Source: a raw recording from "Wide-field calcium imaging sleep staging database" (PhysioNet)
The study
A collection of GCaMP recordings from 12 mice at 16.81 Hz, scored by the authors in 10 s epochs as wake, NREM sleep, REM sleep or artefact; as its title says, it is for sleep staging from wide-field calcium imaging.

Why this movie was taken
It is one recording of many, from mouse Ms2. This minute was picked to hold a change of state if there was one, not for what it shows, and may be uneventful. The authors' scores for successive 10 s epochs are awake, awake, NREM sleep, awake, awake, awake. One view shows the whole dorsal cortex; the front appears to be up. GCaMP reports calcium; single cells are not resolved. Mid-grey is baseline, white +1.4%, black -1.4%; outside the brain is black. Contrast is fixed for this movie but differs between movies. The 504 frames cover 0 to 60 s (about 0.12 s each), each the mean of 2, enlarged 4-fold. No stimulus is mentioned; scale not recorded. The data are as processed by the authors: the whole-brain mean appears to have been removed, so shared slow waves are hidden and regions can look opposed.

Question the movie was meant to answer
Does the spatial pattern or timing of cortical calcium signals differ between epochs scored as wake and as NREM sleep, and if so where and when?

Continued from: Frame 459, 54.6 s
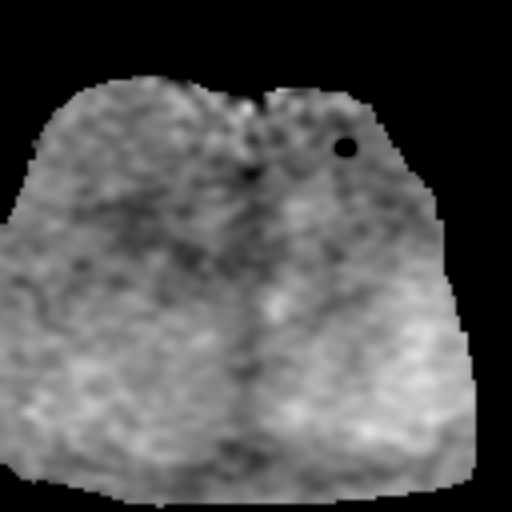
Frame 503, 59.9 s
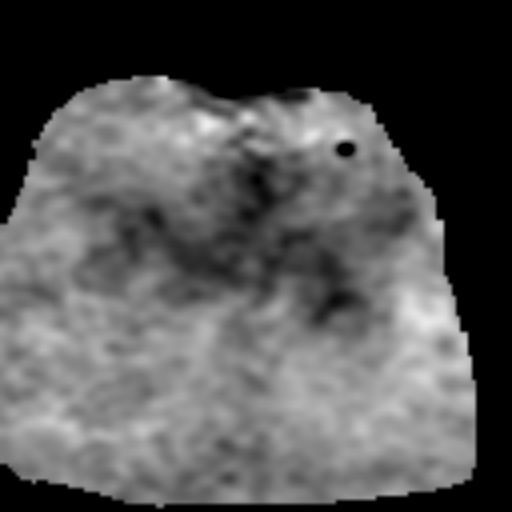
Posterior cortex regains a broad bilateral calcium lead while sensorimotor cortex falls, ending the minute in scored wake. The earlier posterior lead fades by 55.5 to 56.4 s, except over lateral somatosensory or parietal cortex on the frontal-spot side. Posterior areas then rise from 57.3 s and lead strongly at 58.1 to 59.0 s, as motor and anterior somatosensory areas drop on both sides. By 59.9 s frontal cortex recovers and the posterior lead weakens, while the low narrows to medial motor cortex and oblique sensorimotor bands.

Thalamic or neuromodulatory drive probably shifts toward posterior circuits, with mean removal sharpening the contrast. The sharper final bands could include vessels. The frontal midline signal at 55.9 to 56.6 s is probably vascular at its core, though it spreads into both frontal poles.

Overall, wake repeatedly shows posterior-led patterns and shares the frontal and sensorimotor leads seen in NREM, so no regional pattern here marks state. In other recordings of this mouse, posterior leads also fill NREM and REM epochs. The fast bilateral sensorimotor swings are about as small in NREM as in later wake. With one NREM epoch and shared waves hidden, timing differences in the global signal cannot be excluded.

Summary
Cortical areas in this mouse share thalamic, callosal and neuromodulatory input, and GCaMP reports the pooled calcium of their active neurons. With the whole-brain mean apparently removed, the movie shows which regions lead, not total activity. Through the first 20 s of scored wake, the lead alternates between posterior (probably visual and parietal) and frontal-sensorimotor cortex: posterior near 1, 3.1, 4.5 to 6.8, 13.1 and 18.4 s, anterior from 10.3 to 12.8 s. Medial sensorimotor cortex dips in both hemispheres, for about 3 s from 13.7 to 17.0 s and rapidly at 18.7 to 19.8 s. In scored NREM, frontal cortex leads from 20.8 to 22.3 s and again at 24 s; sensorimotor cortex on one side leads from 25.4 to 28.3 s, and frontal cortex on both sides from 29.1 s. Vessel-like disturbances at 8.1 and 30.3 s, and a smaller one at 37.3 s, probably reflect movement or blood-volume change. After return to scored wake, anterior cortex leads to about 43 s, with visual cortex low on one side until then. A somatosensory patch forms abruptly at 46.5 s, a one-sided pattern appears at 52.0 s, and posterior cortex leads at 54.6 and 58.1 to 59.0 s.

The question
The movie answers it only partly. No regional pattern cleanly separates the states. The balance between front and back drifts slowly: averaged over 10 s epochs, frontal minus posterior calcium runs about -0.14, +0.23, +0.40 (NREM), +0.47, +0.24 and -0.25%. The anterior lead is therefore as strong in the wake epoch after NREM as in NREM itself, and the change does not follow the score. Strong posterior leads appear mainly in wake here, apart from one persisting just inside NREM at 20.3 s, but in other recordings of the same mouse they occur in NREM and REM. For timing, the fastest bilateral swings, at 18.7 to 19.8 s, precede the NREM score and shrink to about half after it; NREM shows no clear excess of fast regional swings over wake. One NREM epoch, hidden shared waves and 10 s scoring leave the comparison of global slow waves open.

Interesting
1. Medial sensorimotor cortex dips together in both hemispheres every 0.4 to 0.5 s at 18.7 to 19.8 s. Weaker swings with a similar sensorimotor-against-posterior layout occur in the first 4 s of wake and, in another recording of this mouse, through wake, NREM and REM. This argues against a marker of falling asleep; in other work delta activity also occurs in quiet waking (PMC6476345). Breathing or aliased heartbeat could contribute. EEG, respiration and full-rate data with the global signal kept would test this.

2. Probable hindlimb or trunk cortex on the frontal-spot side dips deepest (15.6, 18.7 s) and also activates most strongly (42.0, 46.9 s), and swings more than its counterpart in another recording of this mouse. The recurrence is fairly clear; its cause is not. Body input from one side, uneven expression or local blood volume could explain it; in other work, sleep brings blood-volume changes larger than sensory responses (PMC7758068). Mapping with limb stimulation, video and a reflectance channel would separate these.

3. Frontal cortex rises and medial sensorimotor cortex sinks about 1 s before both larger disturbances (from 7.0 s before 8.1 s, from 29.1 s before 30.3 s). This could be preparation for movement or early arousal, but the same layout at 14 to 16 s and 21 to 22 s had no such disturbance after it. Confidence is low with two cases. EMG, pupil and haemoglobin-corrected signals, averaged over many events, would test it.

